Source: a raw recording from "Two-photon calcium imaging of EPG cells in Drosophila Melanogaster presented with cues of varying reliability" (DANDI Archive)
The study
The authors image EPG neurons, the head-direction (compass) cells of the Drosophila central complex, in head-fixed flies walking on an air-supported ball, with a bright stripe and/or wind as direction cues. They ask how cue reliability shapes the head-direction signal and how cues are combined and learned.

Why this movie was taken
It is one of many recordings, not chosen for what it shows. A bright stripe rotates around an adult female (fly 30, 60D05/GCaMP7f) in open loop, independent of her turns; its speed, direction and position are not in the file. Two-photon imaging of the protocerebral bridge, which runs across the frame; each half maps the full circle of directions. GCaMP7f brightens with calcium. Top: fluorescence, mean of 12 planes, so depth is lost. Bottom: rise above each pixel's 20th percentile in the clip; leftover brain movement also shows there. 138 frames, 0 to 29.88 s, about 0.22 s apart, two volumes averaged per frame; in-plane motion corrected, smoothed, fixed contrast. Scale not recorded; view may be rotated or mirrored. Ball heading (cumulative degrees, every 1 s, 0-27 s): 0 88 106 105 109 24 -32 24 77 134 73 -9 -61 -74 -31 3 -14 -88 -137 -63 -2 58 4 -29 -5 42 133 130.

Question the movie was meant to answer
How, if at all, does EPG activity across the bridge change over time while the stripe rotates independently of the fly, and does it relate to her own turning?

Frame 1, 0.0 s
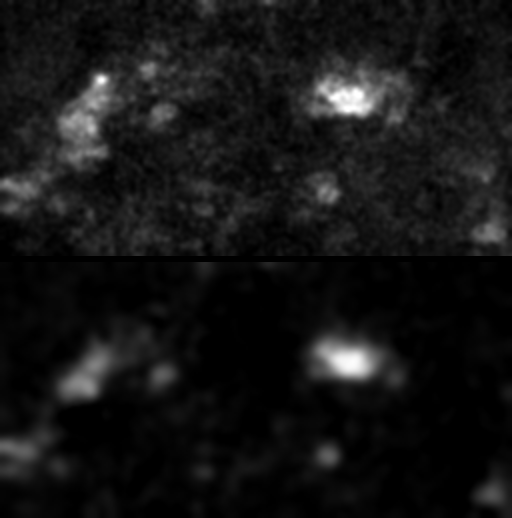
EPG neurons are the fly's compass cells. Each has dendrites in one wedge of the ring-shaped ellipsoid body and sends an axon to one glomerulus of the protocerebral bridge. Known work shows that recurrent excitation and broad inhibition confine activity to one bump of neighbouring cells in the ring. Because the wedges project alternately to the two sides, the bump appears twice in the bridge, once per half. Turning signals, carried largely by PEN neurons, push the bump around, while visual ring neurons anchor it through plastic inhibitory synapses. Rotating the stripe independently of the fly sets these inputs against each other: does the bump follow the cue, her turns, or some compromise?

At the start, the compass already holds a localised estimate. GCaMP7f reports high calcium in two groups of glomeruli, one toward the lateral part of one half and a brighter one in the medial part of the other, with little signal between them. Their separation, about half the bridge's span, fits two copies of one heading. The unequal brightness may reflect uneven labelling, depth or real asymmetry. The small round spots below the arch are probably neurites or cell bodies outside the glomeruli. One frame cannot say which cue set this direction.

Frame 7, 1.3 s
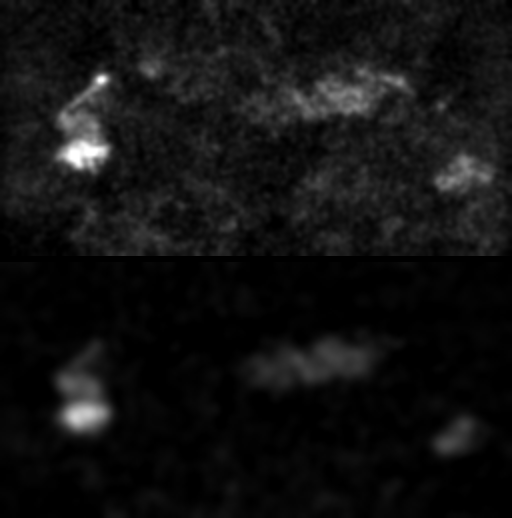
The compass estimate is shifting, with both copies of the bump moving the same way across the bridge, as expected if they encode one heading. In one half, EPG calcium passes to the next, more lateral glomerulus. In the other, the medial group's peak slides toward the midline from the first few frames, dims after about 0.7 s and spreads, while that half's lateral end lights up by 1.1-1.3 s. Medial and lateral ends represent neighbouring directions, so this is the bump wrapping around the circle, not a second heading. Some medial signal is probably leftover calcium, since GCaMP7f decays slowly.

The fly turned about 88° on the ball in the first second, and the bump moves roughly 60° around the circle in that time with no clear delay, so PEN-driven updating could push it this way. The stripe's motion is unknown, so it could equally be pulling.

The round spots below the arch vanished together by 0.2 s, so a brief depth shift probably brought them into view.

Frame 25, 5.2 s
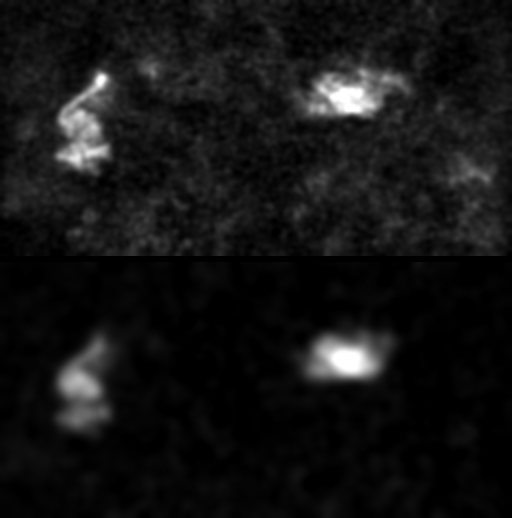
The compass estimate moves to the wrap position, rests there, then reverses. From 2.0 to 3.3 s, EPG activity stays in the lateral-end glomeruli of both halves, with a weaker site near the midline, as expected when one bump straddles the point where the map wraps around. The lateral end that lit first has faded as the other strengthened, so their unequal strength reflects where the bump sits, with labelling or depth perhaps adding to it. This pause accompanies an almost steady ball heading (106-105°), consistent with recurrent excitation holding the bump while turning input is weak.

By 3.9 s, calcium returns to the medial group in one half and to the more medial neighbour in the other. By 4.6 s the lateral end in the half with the medial group is nearly dark, and both copies lie close to their starting places.

The fly later turned back, from 109° at 4 s to 24° at 5 s, but the bump had already moved more than 50° around the circle between 3.3 and 3.9 s, before the 4 s reading. GCaMP7f lag would only hide an even earlier start, so her turn alone explains this poorly. A pull from the stripe is possible, as are brief turns missed by 1 s sampling or slight clock misalignment.

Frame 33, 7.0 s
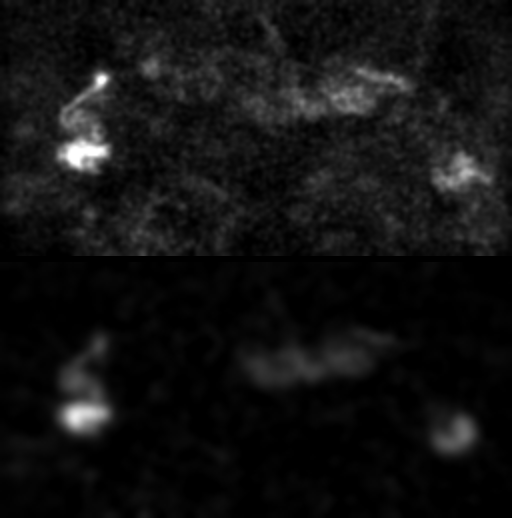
The compass estimate holds, then jumps back to the wrap position. From 5.2 to 6.1 s both copies stay near their starting glomeruli. Faint calcium appears just medial to one copy and just lateral to the other by 5.9 s, a slight onward drift in the same direction around the circle. By 6.3 s the lateral end of the first half is rekindling. By 6.8-7.0 s it dominates, the other half's lateral end lights up, and the bright medial group fades and spreads toward the midline. Falling and rising glomeruli together suggest inhibition keeping one bump while excitation shifts it.

The fly's turns match in sign: heading went from 24 to -32°, then back to 24° at 7 s, and positive turning also accompanied the first wrap. But size fits poorly. The earlier 56° turn produced only a slight drift, and similar headings at 5 and 7 s find the bump in different places. Her turning probably contributes, while stripe pull or imperfect integration shifts the offset; these frames cannot separate them.

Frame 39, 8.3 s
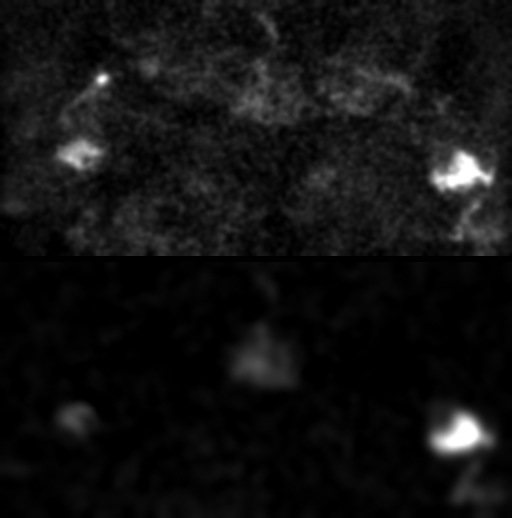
The compass estimate crosses the wrap point, stops just beyond it, and begins to creep back. In the first half, EPG calcium drains from the lateral-end glomerulus and its attached neurite. In the other, the lateral end rises steeply until about 7.6 s as the remaining medial signal disappears. The weak activity near the midline shifts into the first half by 7.4 s, as expected if that half's copy is re-entering at its medial end. The match between halves supports one bump advancing, with shared inhibition silencing the glomeruli it leaves. From then to 8.3 s the lateral end holds a plateau and the midline activity drifts slightly back, roughly 10° around the circle; the first half's slow fade may be partly GCaMP7f decay.

The fly turned from 24 to 77° between 7 and 8 s, again positive, so PEN-driven updating fits the crossing. The stop and slight creep back fit less well, since she was still turning the same way; stripe pull remains possible.

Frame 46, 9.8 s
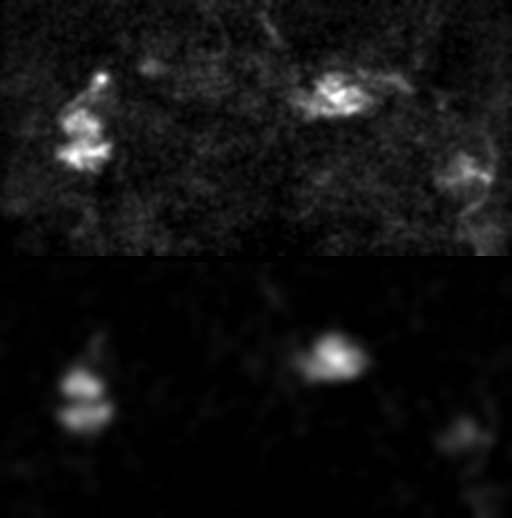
The compass estimate lingers, then reverses back across the wrap point. From 8.3 to 8.7 s EPG activity barely shifts. By 9.2-9.4 s calcium rises again at the first half's lateral end while the other half's lateral end dims. At 9.6 s the bump advances in both copies: the first half recruits the next, more medial glomerulus, and the other half's medial glomeruli light up and brighten sharply by 9.8 s. Weak activity near the midline passes into that half, and its lateral end fades, probably through inhibition plus slow GCaMP7f decay.

The quick step fits her turn in sign, from 134° at 9 s to 73° at 10 s, and roughly in size. The lingering and slow creep before it do not: she turned +57° between 8 and 9 s, so stripe pull may have opposed that turn, or she turned unevenly. The bump is now where it was near 4.1 s, when ball heading was much the same, so self-motion alone could account for the return. Yet the medial group also switched on near 3.8 s, about 5.8 s before, and the matching spacing of these steps would suit a regularly moving stripe.

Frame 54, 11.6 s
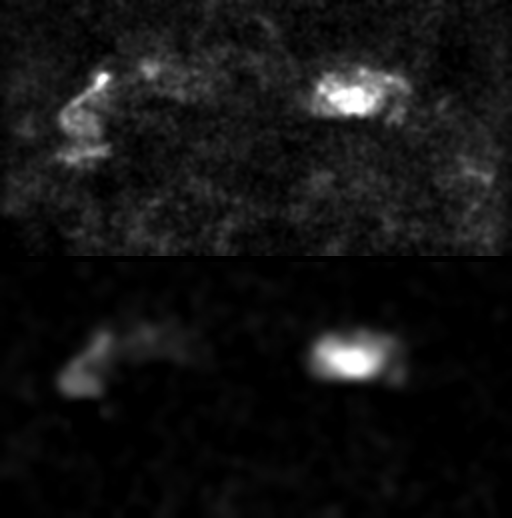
The compass estimate keeps moving away from the wrap point, but more slowly than the jump just before. In the first half, EPG calcium leaves the lateral-end glomerulus, with a brief rebound around 10.7-10.9 s. Its medial neighbour then dims as faint activity appears further medially by 11.3-11.6 s. In the other half, the remaining lateral-end signal fades by about 10.5 s, while the medial group brightens and extends laterally, so both copies still agree on direction.

The fly turned steadily negative, from 73° at 10 s to -9° at 11 s and -61° at 12 s, so PEN-driven updating fits the direction. The bump's shift, roughly one glomerulus, seems smaller than her turn; stripe pull may have opposed it, or integration was weak. Yet a similar position near 6 s accompanied a similar ball heading (-32°), so the offset may be near its earlier value again.

The copies now differ strongly in brightness. Since one bump feeds both, uneven labelling or depth probably contributes, though turn-related asymmetry is possible.

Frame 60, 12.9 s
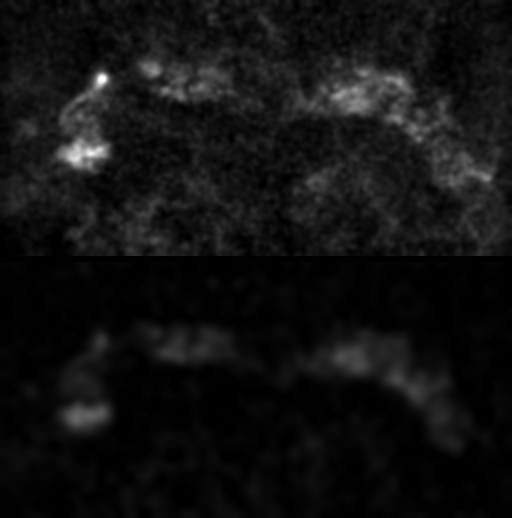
The compass loses its sharp estimate: the bump weakens and spreads around much of the circle instead of moving as one peak. By 12.0-12.4 s the first half's lateral-end glomerulus has rekindled, while the bright medial group in the other half fades and leaks toward the midline, a partial return toward the wrap position. From 12.6 s, calcium also extends in the opposite direction, laterally from that medial group and, by 12.9 s, across the first half's medial glomeruli. Because both halves broaden in matching ways, a real change in EPG activity is more likely than a depth shift.

Turning slows over this time (-61° at 12 s, -74° at 13 s), so the early return opposes her turn, and the later spread is large for it. The partial return comes about 5.8 s after the full one that began near 6.3 s, when she was turning positively. Stripe and self-motion input may be competing over which way round to go, or the bump may be jumping, with old calcium lingering as GCaMP7f decays. Reduced walking could also weaken it, but walking speed is not recorded.

The brightness difference between copies at 11.6 s has largely gone. The bump now lies over different glomeruli, so uneven labelling or depth among glomeruli could still explain it.

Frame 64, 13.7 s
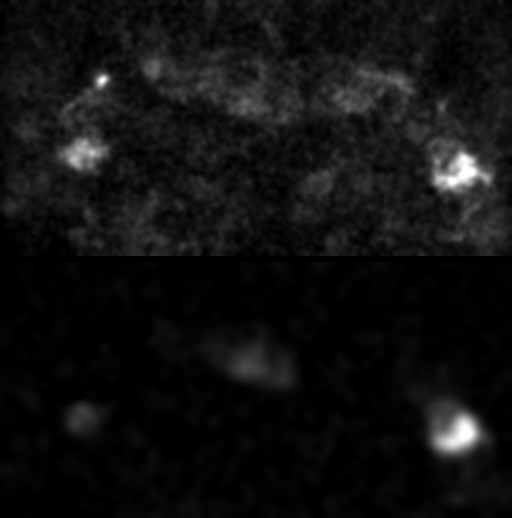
The compass estimate re-forms as a sharp bump after sweeping quickly around much of the circle. In the first half, EPG calcium passes from mid-half glomeruli to those beside the midline. In the other, it travels from the medial group through intermediate glomeruli to the lateral end, which lights by 13.1 s and intensifies until 13.5-13.7 s. The glomeruli left behind darken, suggesting that broad inhibition restores a single winner. The first half's lateral end stays faintly lit, as expected near the wrap point.

The bump is back near its 8.3 s position, having gone almost once around in one direction apart from brief reversals. Over 9-13 s the fly turned only about -208°, and between 13 and 14 s she turned +43°, against the sweep. Stripe pull is therefore a likely driver, though unsampled turns remain possible.

The spread of activity at 12.9 s was therefore brief. It could have been a bump caught in rapid transit or a short contest between two sites, which frame averaging and GCaMP7f decay would make hard to tell apart.

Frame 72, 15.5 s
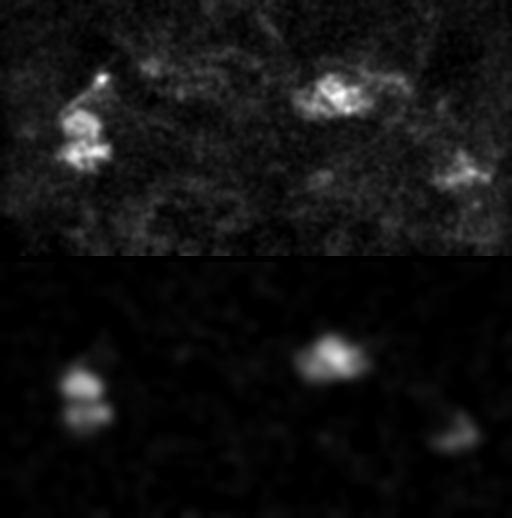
The compass estimate crosses the wrap point again, slowly and then in a quick step, completing about one full circuit since 9.8 s. From 13.7 to 14.8 s EPG calcium falls gradually at the second half's lateral end and builds at the first half's, while weak activity beside the midline passes toward the second half. By 15.3 s the first half's next medial glomerulus has joined in; by 15.5 s it outshines the lateral end, and the second half's medial group flares as its lateral end dims. The matching shifts indicate one bump moving, with inhibition and GCaMP7f decay clearing the old site.

This is the direction that accompanied negative turns earlier, yet the fly turned +34° between 14 and 15 s and only -17° by 16 s. Over the circuit her net turn was roughly -90°. The same quick step also came near 3.8 and 9.7 s, so it has now happened three times at spacings of 5.7-5.9 s, although the bump moved back and forth in the first of these cycles and all the way round in the second. A steadily rotating stripe would explain that timing better than self-motion alone, but its position is unknown. Repeated lingering at the wrap point hints at a sticky state, or at uneven sampling of glomeruli there.

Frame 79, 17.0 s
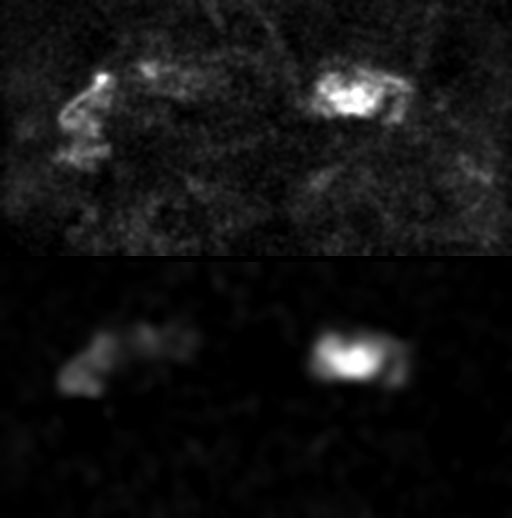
The compass estimate settles after its quick step, then moves slowly away from the wrap point. By 15.9 s EPG calcium has largely left the lateral ends of both halves, and activity concentrates in the first half's next medial glomerulus and the second half's medial group, where it changes little until about 16.4 s. From 16.6 s the bump advances: the second half's peak shifts laterally and its next glomerulus begins to light, while the first half's glomerulus fades as faint activity spreads toward mid-half.

The fly turned only -17° between 15 and 16 s, then -74° by 17 s, so PEN-driven updating fits both the lull and the direction, though a continuing stripe pull is equally compatible.

The strong brightness difference between copies has returned with the bump near its 11.6 s position, which points to labelling or depth differences between glomeruli. Since both episodes also involve negative turning, turn-related asymmetry remains possible.

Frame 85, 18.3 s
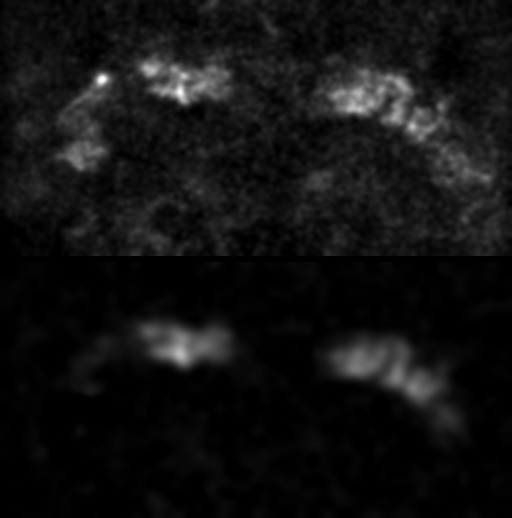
The compass estimate resumes its sweep away from the wrap point, slowly and then faster. Until about 17.7 s the second half's medial group stays bright while EPG calcium builds in the first half's mid-half glomeruli and its more lateral glomerulus fades. From 17.9 s the second half recruits successively more lateral glomeruli as its medial group dims, and the first half's activity extends medially. The profile is somewhat broad but, unlike at 12.9 s, it stays a single bump in matching places in both halves. Its dimness probably owes much to the glomeruli it is crossing, many of which are dim even at rest, with frame averaging and GCaMP7f decay adding smear.

The fly turned -49° between 17 and 18 s, which fits the direction. More telling, the medial group dims about 5.6 s after it last did so, although her net turn over that time was only about -50°. Near-regular circuits suggest a steadily rotating stripe pulling the compass, though its motion is unrecorded.

The copies' brightness difference again vanishes on leaving this position, favouring glomerulus-dependent labelling or depth.

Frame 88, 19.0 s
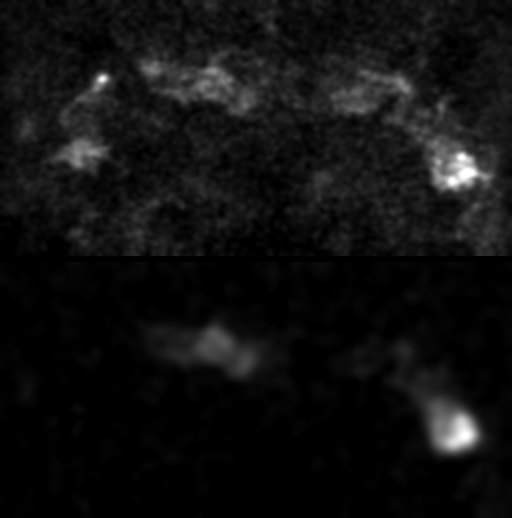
The compass estimate sharpens again as it nears the wrap point, while the fly turns the other way. In the second half, EPG calcium passes through the intermediate glomeruli to the lateral end, which first lights weakly at 18.5 s and then brightens steeply to 19.0 s as the glomeruli behind it go nearly dark. In the first half, activity shifts medially to glomeruli close to the midline, so both copies agree. A somewhat broad profile narrowing to one peak is expected if recurrent excitation rebuilds the bump and shared inhibition clears the old site, although the lateral-end glomerulus is also an inherently bright one.

Ball heading rose from -137° to -63° between 18 and 19 s, a direction that should push the bump back. The same approach at 13-14 s also ran against a positive turn, so stripe pull overriding PEN-driven updating is now better supported, though the stripe's position remains unknown.

The copies are unequal again, with the second half's the brighter, as it was near 17.0 s. She was turning negatively then and positively now, so the sign of her turn does not set which copy is brighter; glomerulus-dependent labelling or depth is the simpler explanation.

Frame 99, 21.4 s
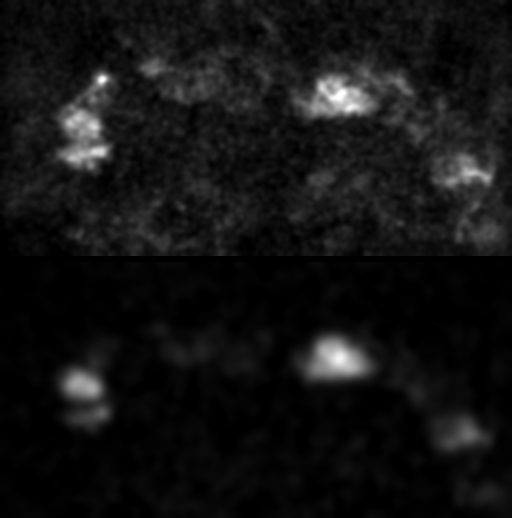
The compass estimate creeps across the wrap point, backs up briefly, then jumps onward. From 19.4 to 20.5 s the second half's lateral end stays bright and then dims slightly, while EPG calcium builds at the first half's lateral end and its weak medial activity shifts toward the midline. At 20.7-20.9 s both copies briefly spread back toward their earlier glomeruli, and at 21.2 s old and new sites are lit together. By 21.4 s the first half's next medial glomerulus and the second half's medial group dominate, leaving fading lateral-end signals that are partly GCaMP7f decay.

The fly turned about +60° in each second from 19 to 21 s, against this direction, then -54° by 22 s. PEN-driven input may therefore have slowed and briefly reversed the bump until her turn reversed; alternatively the backward spread is part of the jump, since a fainter one preceded the step at 15.0 s. The circuit since 15.5 s took about 5.9 s, close to the previous ones, despite a slightly positive net turn. This strengthens the case for a steady stripe pull, with self-motion perhaps modulating it. Another hold and jump here supports a sticky wrap position, or uneven sampling.

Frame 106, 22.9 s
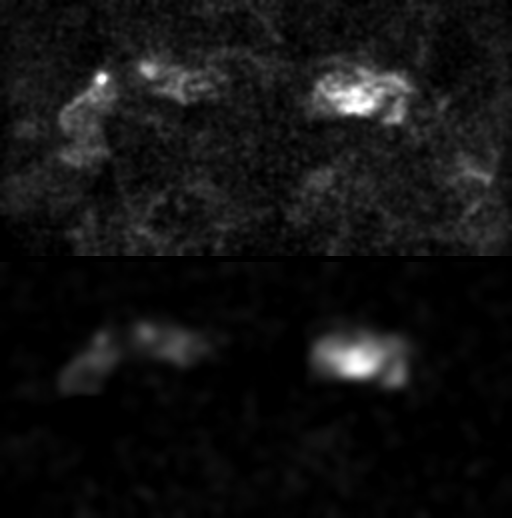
The compass estimate finishes clearing the wrap point, settles, then moves on smoothly. By 21.8 s EPG calcium at the second half's lateral end has faded while its medial group brightens, so one peak again dominates, as expected from recurrent excitation and shared inhibition. From 22.2 s that group extends laterally, and its next glomerulus lights by 22.5 s and strengthens to 22.9 s. In the first half, lateral activity weakens steadily as mid-half glomeruli light, so both copies advance together.

The fly turned -54° between 21 and 22 s and -33° by 23 s, so PEN-driven updating fits the direction. But the same advance began near 16.6 s, about 5.9 s earlier, and her net turn since then was slightly positive. Steady stripe pull, briefly helped by her turns, remains the better account.

The brightness difference between copies returns at this position, again during negative turning. Yet it was also present at 0 s, before a +88° reading, which favours glomerulus-dependent labelling or depth over turn-related asymmetry.

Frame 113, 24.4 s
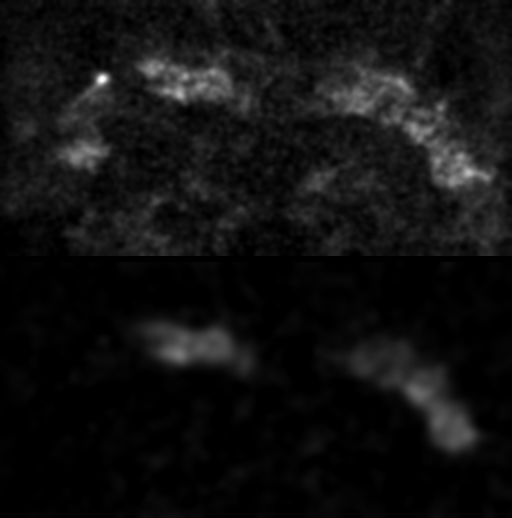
The compass estimate sweeps toward the wrap point, opposite to the direction that her turn should push it. In the second half, EPG calcium in the medial group fades steadily as successively more lateral glomeruli light from 23.1 to 23.6 s. The lateral end joins by 24.0 s and is among the brightest by 24.4 s. The first half's lateral glomerulus drains by about 23.6 s while its mid-half glomeruli brighten, and activity then spreads toward the midline. The bump stays single and matched across the halves; it looks weak largely because the glomeruli it crosses are dim even at rest, with smear from GCaMP7f decay and frame averaging. The first half's lateral end also brightens faintly at 24.0-24.2 s, out of step with the bump.

The fly turned +24° between 23 and 24 s and +47° by 25 s, yet the bump advanced about 100° over the interval, with at most a brief pause near 23.7 s. It passes here about 6 s after the similar stage at 18.3 s, although her net turn since then was roughly +130°. Steady stripe pull overriding PEN-driven updating is therefore better supported still.

The copies' brightness difference vanishes again, now during positive rather than negative turning, which favours glomerulus-dependent labelling or depth.

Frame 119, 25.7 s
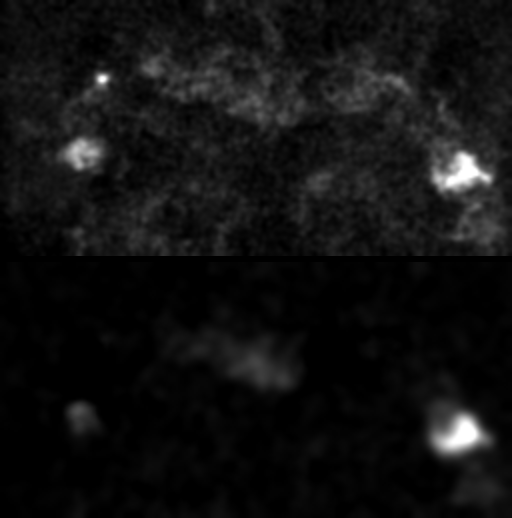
The compass estimate condenses into one strong peak at the wrap point and then lingers there. In the second half, EPG calcium rises steeply at the lateral end from 24.4 to about 25.1 s, while the glomeruli behind it fade in sequence. In the first half, activity drifts toward the midline and weakens, and the lateral end rekindles by 25.5-25.7 s, the first sign of onward crossing. This again fits recurrent excitation rebuilding the bump while inhibition clears its trail, though display saturation may hide further growth.

The fly turned +47° between 24 and 25 s and +91° by 26 s, which should drive the bump back, yet it slows without visibly reversing. Stripe pull may be balancing PEN-driven updating, but holds here also suit a sticky wrap position. The peak arrives about 6 s after its 19.0 s counterpart, despite roughly +105° of net turning, supporting a steady pull.

The copies become unequal again without a change in turn sign, favouring position-dependent labelling or depth.

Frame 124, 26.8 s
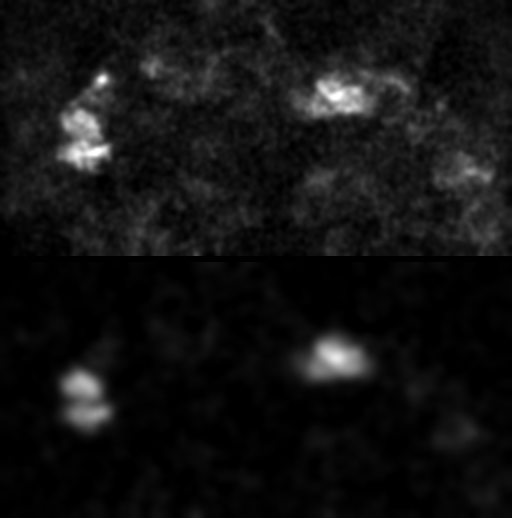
The compass estimate crosses the wrap point, slowly and then in a quick step, with little net turning to drive it. Until about 26.0 s the bump barely moves. EPG calcium then drains from the second half's lateral end and builds at the first half's, while weak activity passes through the midline into the second half. By 26.6 s that half's medial group and the first half's next medial glomerulus are lighting, with faint activity also spreading back to earlier glomeruli in both copies, as happened just before the jump near 21 s. Both new sites brighten sharply by 26.8 s as the old lateral end nearly goes dark, consistent with excitation rebuilding the bump and inhibition clearing its former site.

The fly turned +91° between 25 and 26 s but only -3° by 27 s, so the crossing begins about when opposing PEN drive would cease. Stripe pull, now unopposed, is the likely driver. This stage recurs 5.4 s after 21.4 s despite roughly +95° of net turning. Because the backward spread appears here without strong positive turning, it may belong to the jump itself.

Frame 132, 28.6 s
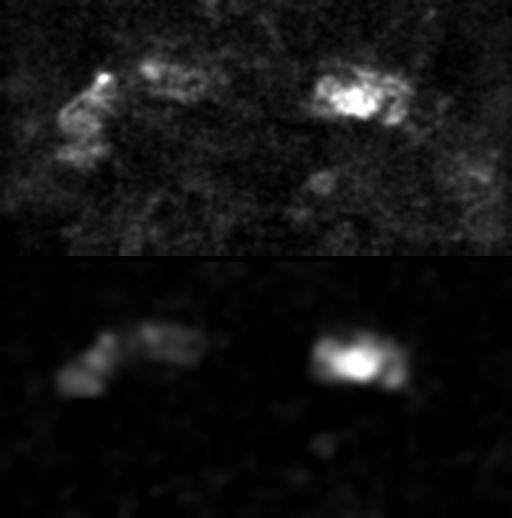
The compass estimate settles after its wrap crossing, then resumes its slow advance around the circle. From 26.8 to 27.7 s EPG calcium mostly drains from the first half's lateral end, leaving its next medial glomerulus and attached neurite active, while the second half's medial group strengthens. At 27.9 s the lateral end briefly rekindles as that medial group dims slightly, a small backstep like the rebound at 10.7-10.9 s, though a transient depth shift could contribute. By 28.4-28.6 s the first half's lateral activity weakens and mid-half glomeruli light, while the second half's peak shifts laterally and recruits its next glomerulus. The match between halves supports real bump movement.

The ball record ends at 27 s, so self-motion cannot be tested for most of this interval. Yet the same lateral recruitment occurred about 5.9 s earlier, so the rhythm continues, consistent with steady stripe pull.

The second half's copy is again much brighter here, as on previous passes, supporting a position-dependent difference.

